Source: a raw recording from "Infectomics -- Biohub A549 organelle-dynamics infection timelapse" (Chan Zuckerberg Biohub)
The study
Live A549 human lung adenocarcinoma cells carrying fluorescent reporters are filmed in 3D over time on Mantis, a combined label-free and light-sheet microscope. With this marker the archive holds 45 Zika virus fields (MOI 5) and 9 uninfected control fields.

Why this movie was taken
It is one field of well A4, Zika virus at MOI 5, in a collection on organelle dynamics during infection; it was not chosen for what it shows. Left panel: fluorescence, green = SEC61B (endoplasmic reticulum), magenta = pAL17 (viral infection reporter). From general knowledge, not the record, sensors of this kind are anchored in the ER and move into the nucleus once cut by the viral protease. Right panel: label-free phase of the same field, one plane. 57 frames, 30 min apart, 5 h to 33 h after infection (taking the archive's 'hours post perturbation' as the first frame); 0.260 µm per pixel. The caption's 'frames empty, shown black: 9' probably means frame number 9. Fluorescence is a projection that may not span the cells' whole depth, shown with gamma 0.7 and fixed contrast; the brightest parts can saturate. No correction for bleaching, drift or focus.

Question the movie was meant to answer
Do the ER marker, the infection reporter and the cells' shape change over this period after Zika virus is added, and if so when and in which cells?

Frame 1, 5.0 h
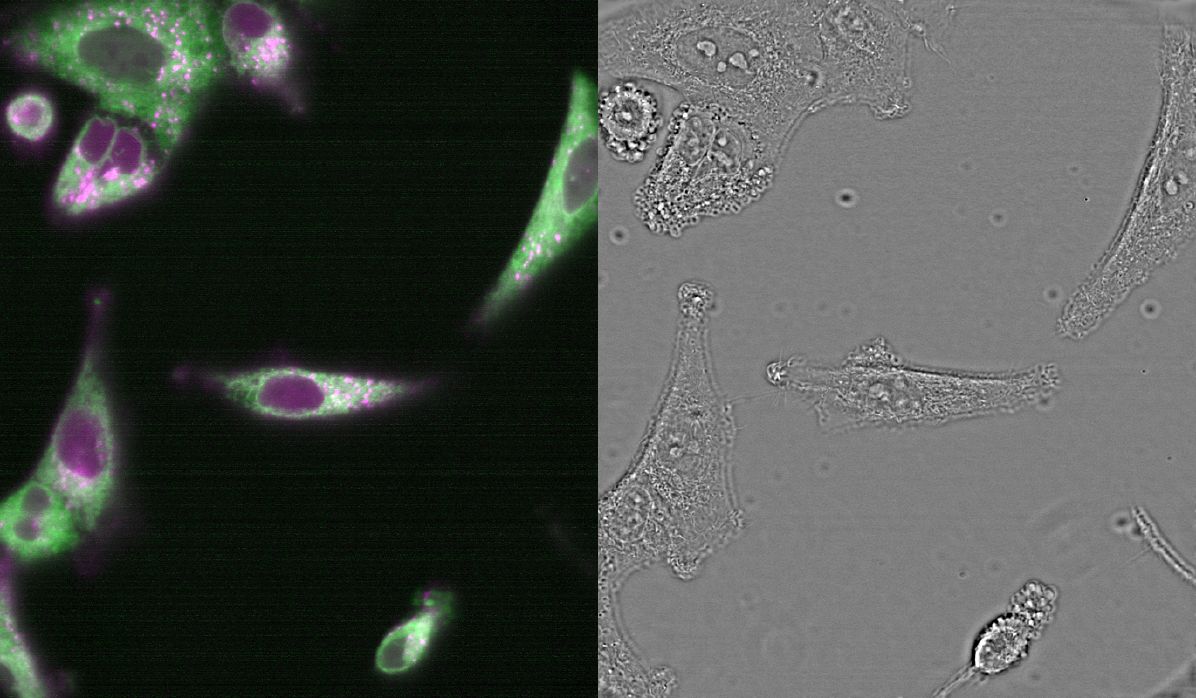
These A549 lung epithelial cells make membrane and secretory proteins at the ER, where SEC61B is part of the translocon. Zika virus depends on the same membrane: in other work, its polyprotein is translated there, NS2B-NS3 protease cuts it on the cytosolic face, and the remodelled ER houses genome replication. The movie tests whether the ER, the protease reporter and cell shape change as infection proceeds, and in which cells.

At 5 h, most cells look intact. SEC61B fills the cytoplasm as a dense network and outlines the nuclei as the nuclear envelope, without an obvious juxtanuclear mass of collapsed ER. Phase shows spread or spindle-shaped cells with distinct nucleoli, though one cell is already rounded and another is compact, so a few were loosely attached or stressed from the start.

pAL17 already fills the nuclei of several cells, including the central spindle cell and the binucleate-looking one, but is weak in the large flat cell's nucleus. Uninfected cells from another well show the same nuclear fill and the same cytoplasmic puncta at this age, so this is a baseline that needs no viral protease, probably free or background-cut reporter. Its faint presence in thin cell tips with little SEC61B fits a soluble fraction. The puncta may be lysosomes or aggregates. Each cell's later rise above its own baseline will be the useful measure.

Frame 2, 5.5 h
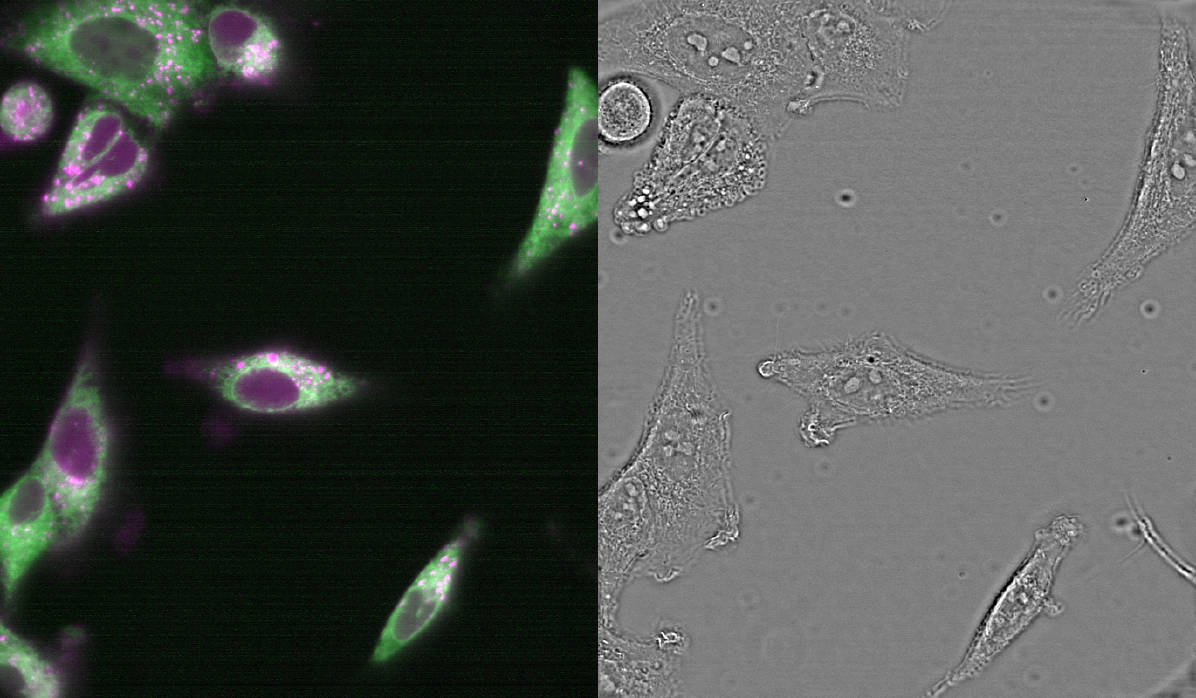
Motility and spreading, rather than infection, account for most of the change in this half hour. The central cell widens, draws in its long end, leaving fine processes like retraction fibres, and pushes out a ruffled protrusion on its flank; its ER and puncta shift with the cytoplasm. The protrusion carries faint pAL17 but almost no SEC61B, as expected if actin-driven lamellae advance before ER tubules fill them and some reporter is soluble.

The compact lower cell has elongated into a spindle, so it was probably still spreading or temporarily contracted, not dying as its earlier stressed look might have suggested. The rounded cell stays round but loses its blebbed rim, and puncta now scatter across it; mitotic rounding or loss of adhesion are both possible.

pAL17 stays high in the same nuclei and low in the large flat and lower spindle cells. This shows no new reporter translocation, and SEC61B still forms a network and nuclear rim.

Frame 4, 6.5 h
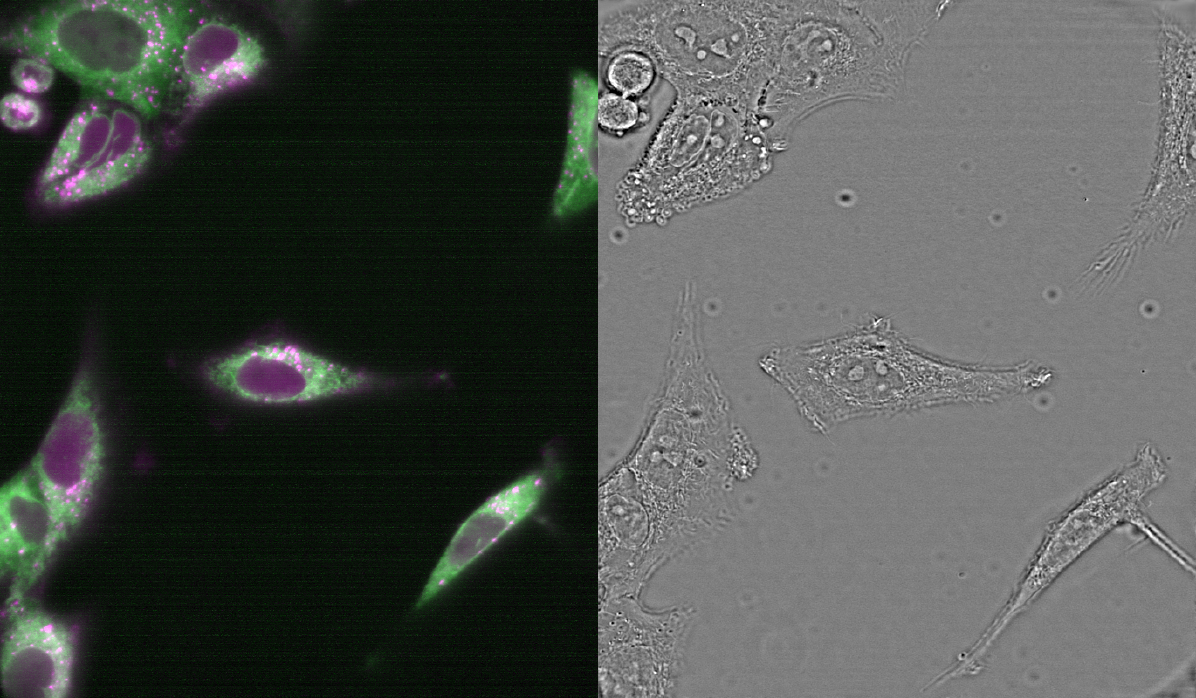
The round cell has completed mitosis: it is still single at 6.0 h, and by 6.5 h two smaller round cells sit side by side. This settles the earlier ambiguity in favour of mitotic rounding over loss of adhesion. Both daughters hold SEC61B and bright pAL17 puncta, so cytokinesis shared out ER and punctate structures; neither has yet flattened or shows a clear interphase nucleus. At least this cell was still cycling after virus was added, though whether it is infected is unknown.

The central cell has switched its direction of protrusion. It loses the flank ruffle and by 6.0 h pushes a ruffle from its long end, which then narrows. pAL17 again marks this tip while most SEC61B stays behind, supporting ER lagging the lamella. The lower spindle cell migrates and meets a thin fibre or process.

Nuclear pAL17 shows no clear new rise, and SEC61B remains reticular, so no infection response is evident.

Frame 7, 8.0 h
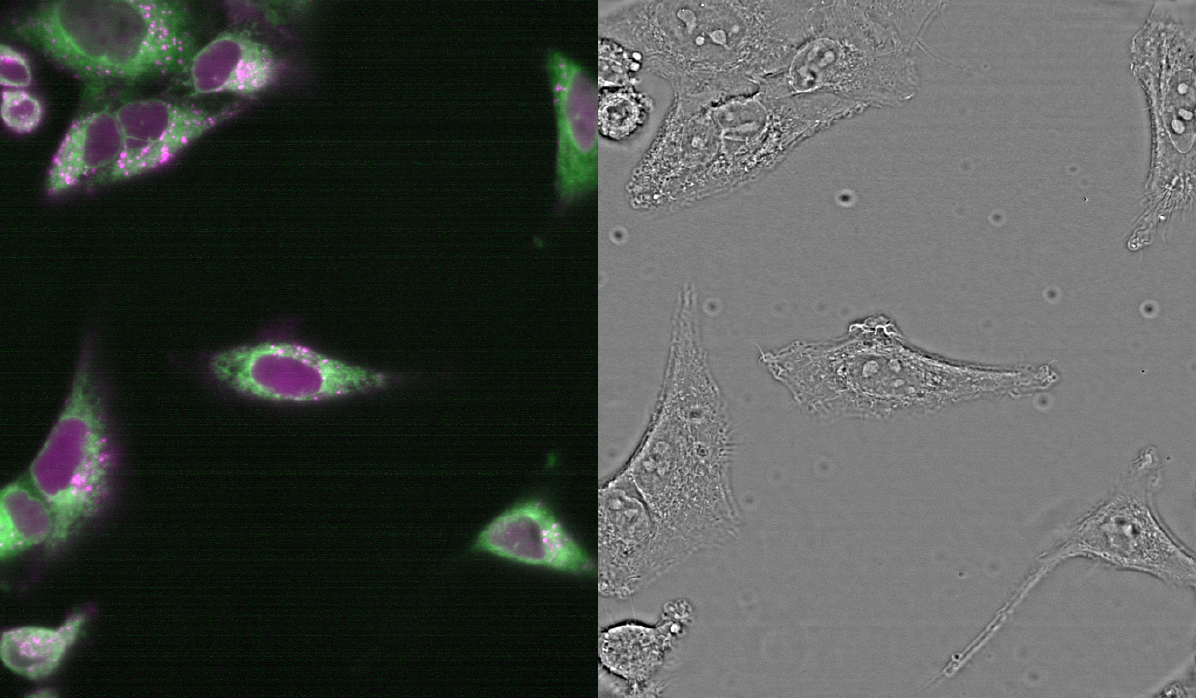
The lower spindle cell is reorienting its migration toward the fibre it met. Its nucleus, ER and most puncta move to that side in steps, the puncta gathering ahead of the nucleus, while a long, narrow tail with almost no SEC61B trails behind. The central cell forms another flank ruffle by 8.0 h, again with pAL17 but little SEC61B.

Of the two daughters, the upper one has a clear SEC61B-rimmed nucleus filled with pAL17, already visible by 7.0 h. The lower seems to follow, though both remain rounded. Return of reporter so soon after nuclear reassembly suggests a soluble, import-competent pool, without requiring fresh viral cleavage.

The cell at the lower left edge has most likely divided. It is flat at 7.0 h; at 7.5 h it is a smooth sphere whose ER rings a clear centre without a nuclear rim, as in mitosis; by 8.0 h a smaller, blebbing cell remains, its sister probably out of view. Contraction is the less likely alternative.

The binucleate-looking cell re-spreads. Nuclear pAL17 begins to climb in the central cell, to about a fifth above its steady 5 to 6.5 h level, and slightly in the left spindle cell, while it falls in the binucleate-looking cell. This may be the first viral cleavage: in other work a similar ER-anchored reporter starts entering nuclei about 8 h after dengue infection [PMC9640912]. SEC61B remains reticular.

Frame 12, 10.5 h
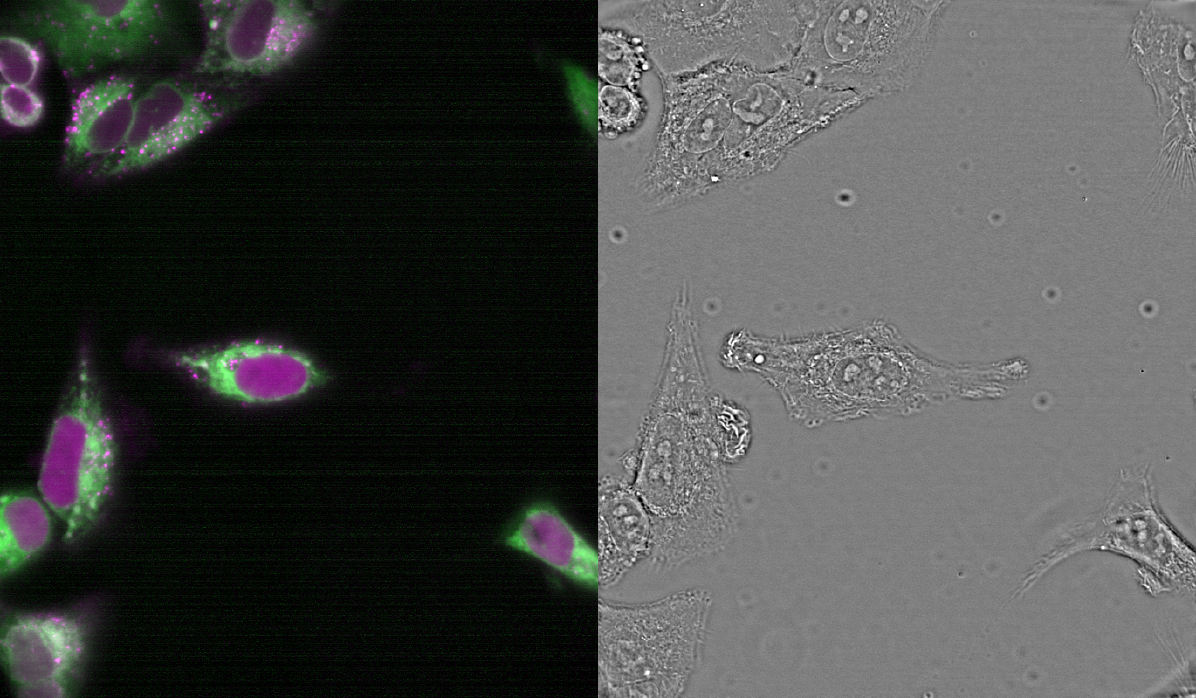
The first cell-specific sign of infection is probably building. Nuclear pAL17 has climbed since about 8 h in the left spindle cell with its edge neighbour and in the lower spindle cell, and in the central cell it has levelled off at about 1.6 times its starting value by 10 h. The binucleate-looking cell's nuclei instead keep losing signal, as nuclei in uninfected fields do. That contrast argues against a field-wide brightness change and fits viral protease freeing reporter for import, although altered expression or nuclear depth could contribute.

In the central and left spindle cells, SEC61B also gathers into brighter patches beside the nucleus and along the narrowing cytoplasm, clearest from 10.0 h. This may be early ER remodelling, or ER crowded by the changing cell shape.

Motility continues: the lower spindle cell retracts its long tail, and ruffles form at the central cell's tip and the left cell's flank. The lower-left cell re-spreads by 8.5 h with a SEC61B-rimmed nucleus and flattens, as a cell does after division, ruling out death by detachment. Both upper-left daughters now have pAL17-filled nuclei but remain round.

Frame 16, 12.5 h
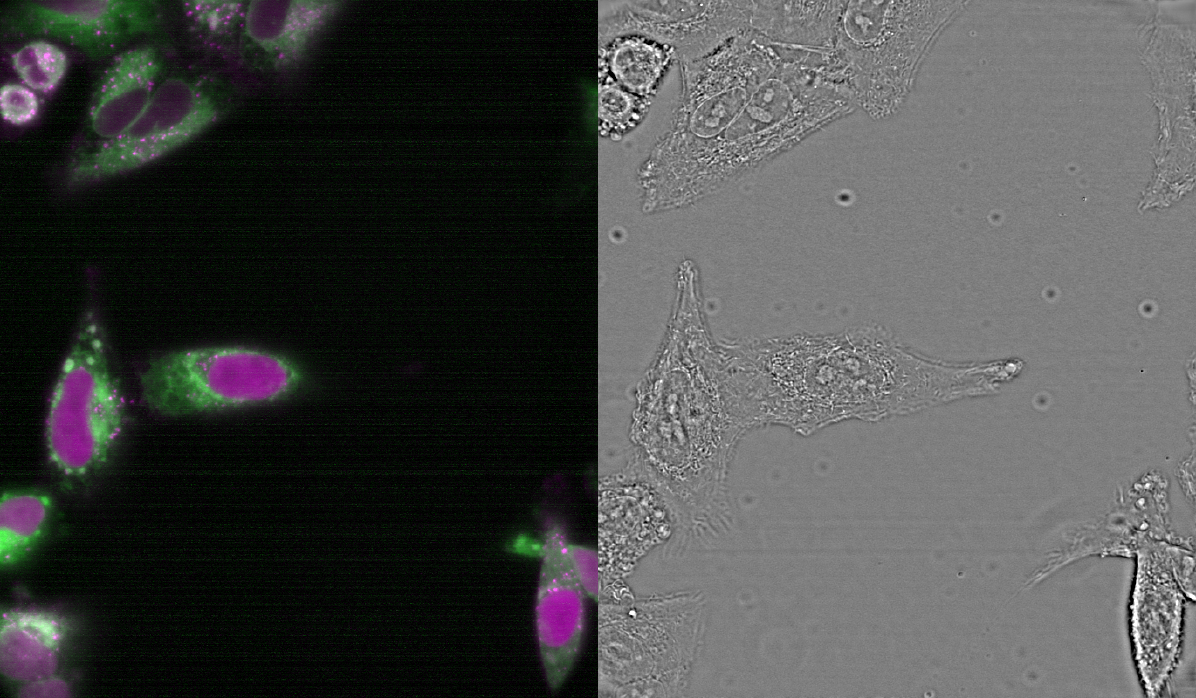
The left spindle cell is now reorganising part of its ER, which strengthens the case for infection there. From 11.0 h SEC61B condenses into discrete rounded bodies along its narrow process and then around the nucleus, persisting and enlarging by 12.5 h; pAL17 overlaps several of them. They could be stacked or convoluted ER, as known from flavivirus infection, or aggregates of overexpressed reporter. Its nucleus stays full of pAL17 and becomes indented, perhaps by crowding or tension.

The central cell argues the other way: after its lamella meets the left cell around 11.5 h, its ER spreads into that side as an open network. Its earlier bright patches were therefore probably crowding in a narrow process, although its nuclear pAL17 stays high.

A thick, motile cell that had been probing in from below pushes its body into view by 11.5 h and elongates against the lower spindle cell, whose nucleus shifts away toward the right edge, leaving an SEC61B-rich knot behind. The newcomer has bright nuclear pAL17 but little SEC61B, so expression varies between cells. The binucleate-looking cell's nuclei continue to fade, and both daughters remain round.

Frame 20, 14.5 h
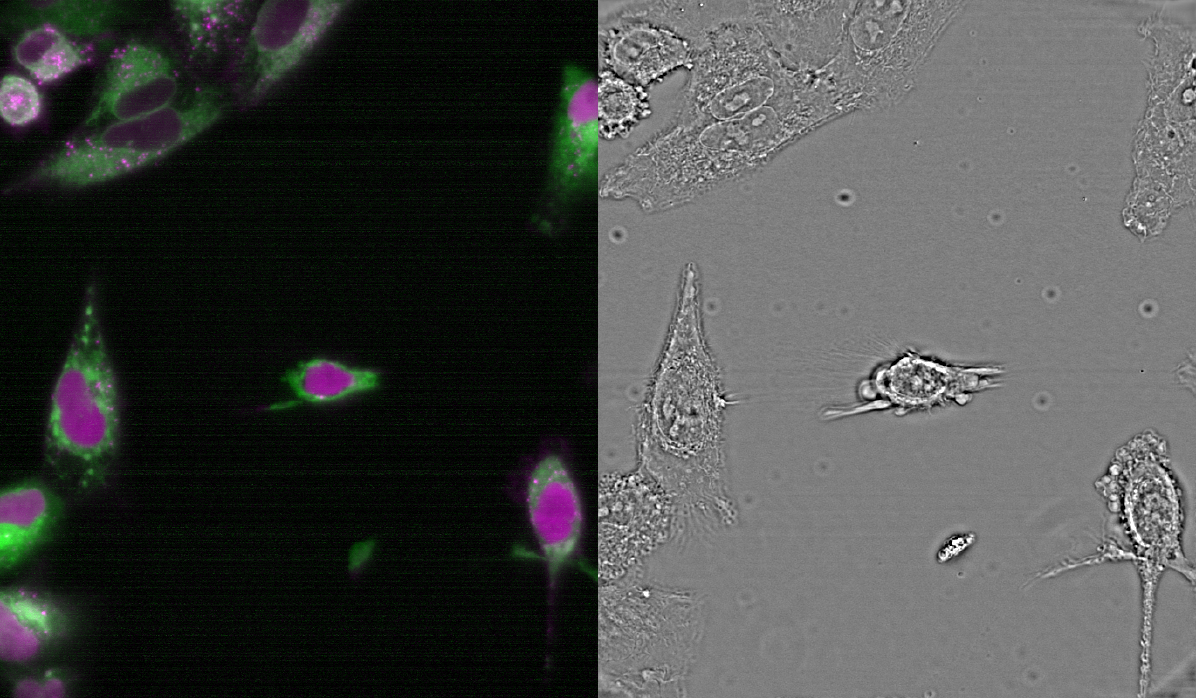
The central cell has abruptly collapsed, probably entering apoptosis. It is still spread and ruffling at 14.0 h, having largely drawn away from the left cell. By 14.5 h it is shrunken and blebbed, with retraction fibres left behind, and its SEC61B is packed tightly around a much smaller nucleus. pAL17 remains nuclear, so the nuclear envelope still holds; that argues against lysis or mitosis past envelope breakdown. Infection could be the cause, given its earlier pAL17 rise, but its ER was an open network just before collapse, and stress or phototoxicity remain possible. An SEC61B-containing fragment also appears nearby, its origin unseen.

The left cell's SEC61B bodies become smaller and more scattered, so they are dynamic. In contrast, the two cells at the left edge below it gather SEC61B into a dense cap against one side of a pAL17-filled nucleus, a better candidate for viral ER remodelling than the scattered bodies.

The newcomer migrates behind a SEC61B-poor lamella, trailing a thin tail with ER bodies gathered at its base. The lower spindle cell's nucleus has left view, with only its SEC61B-rich tail remaining. The upper daughter begins spreading; the binucleate-looking cell's nuclei stay dim.

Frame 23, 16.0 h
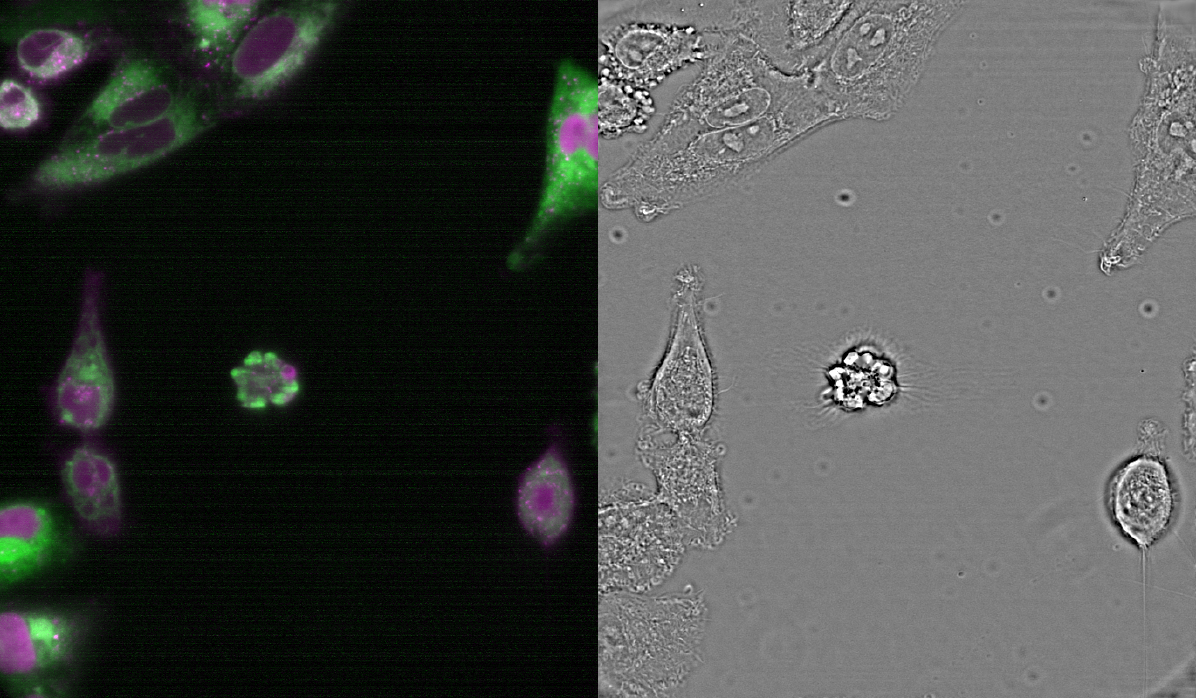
The left spindle cell divides, so its nuclear pAL17 loss reflects mitosis rather than a change in viral protease activity. By 15.0 h pAL17 has spread through the cytoplasm while SEC61B still outlines the nuclear region, suggesting the permeability barrier fails before the envelope membrane fully disperses. The cell draws in at 15.5 h, with ER excluded from its centre. By 16.0 h two daughters have SEC61B-rimmed nuclei regaining pAL17, confirming a mobile, import-competent pool. Their ER is more reticular and the rounded bodies mostly gone, at least during division.

The lower-left cell's SEC61B cap condenses by 15.5 to 16.0 h into a compact mass pressed against its pAL17-filled nucleus, while SEC61B globules gather in a cell at the top edge. These are the first clear juxtanuclear ER masses here, and they suit viral replication compartments, which in other work form beside the nucleus from remodelled ER [PMC13517270]; SEC61B aggregation is not excluded.

The newcomer has pulled in its lamella and rounded. At 16.0 h its pAL17 shifts from nucleus to cytoplasm, probably early mitosis. The lower spindle cell's last tail leaves view.

The central cell's collapse now strongly resembles apoptosis: SEC61B packs into blebs that enlarge, and nuclear pAL17 is lost by 15.0 h except in one peripheral body, perhaps a nuclear fragment or reporter-filled bleb. The binucleate-looking cell's nuclei stay dim.

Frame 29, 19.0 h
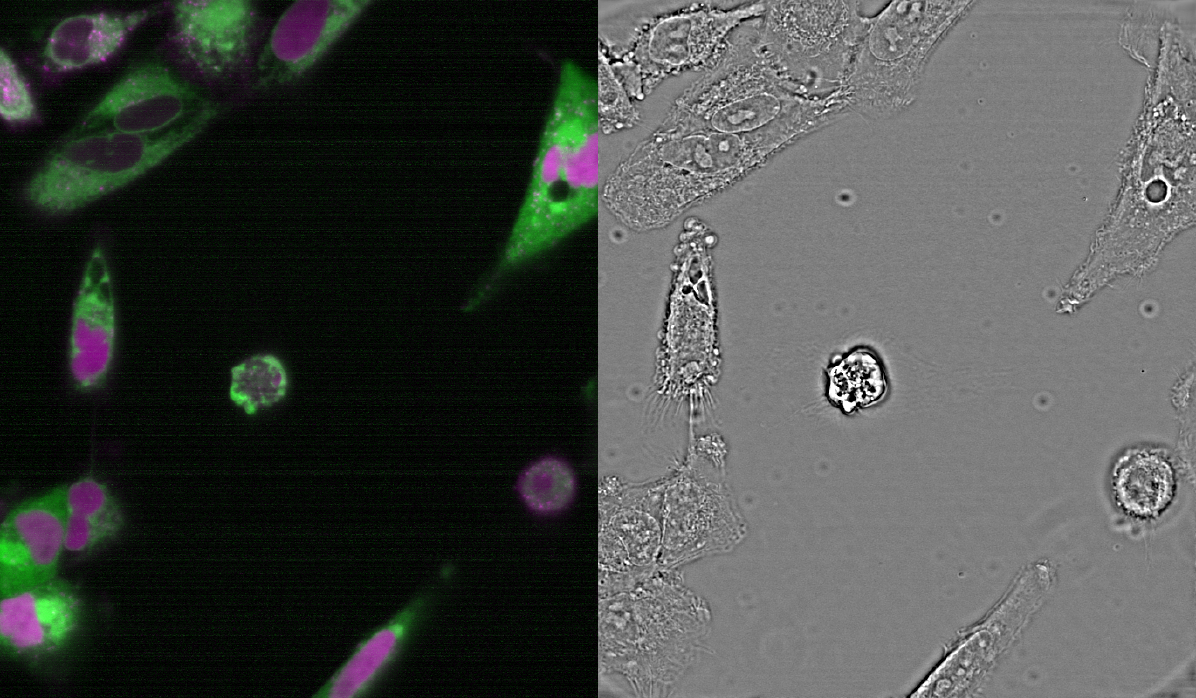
The left spindle cell's daughters complete nuclear re-import, but the rounded SEC61B bodies return in one of them, so mitosis cleared them only transiently. pAL17 fills both nuclei by 16.5 h. In the upper daughter, bodies line the tapering process from 17.5 h, and by 19.0 h SEC61B borders dark vacuole-like spaces as this cell narrows and retracts from its sister. The sister's nucleus becomes deeply bilobed, perhaps from squeezing or imperfect segregation.

The right-edge cell forms a vacuole beside its pAL17-bright, lobed nucleus, visible by 17.5 h and enlarging. In other work some Zika strains cause ER-derived vacuolation [PMC6971992], but here no distinct SEC61B rim reveals its origin, and macropinocytosis or stress could explain it.

A different spindle cell crawls in from the bottom edge behind a lamella at 17.5 to 18.0 h, with a pAL17-filled nucleus and bright SEC61B bodies beside it. The lower spindle cell left past the right edge about two hours before, so the two should not be taken as one cell.

The newcomer is still round and undivided at 19.0 h, so mitosis is delayed or was misread. The apoptotic cell changes little. The binucleate-looking cell's nuclei stay dim, still arguing against a field-wide pAL17 rise.

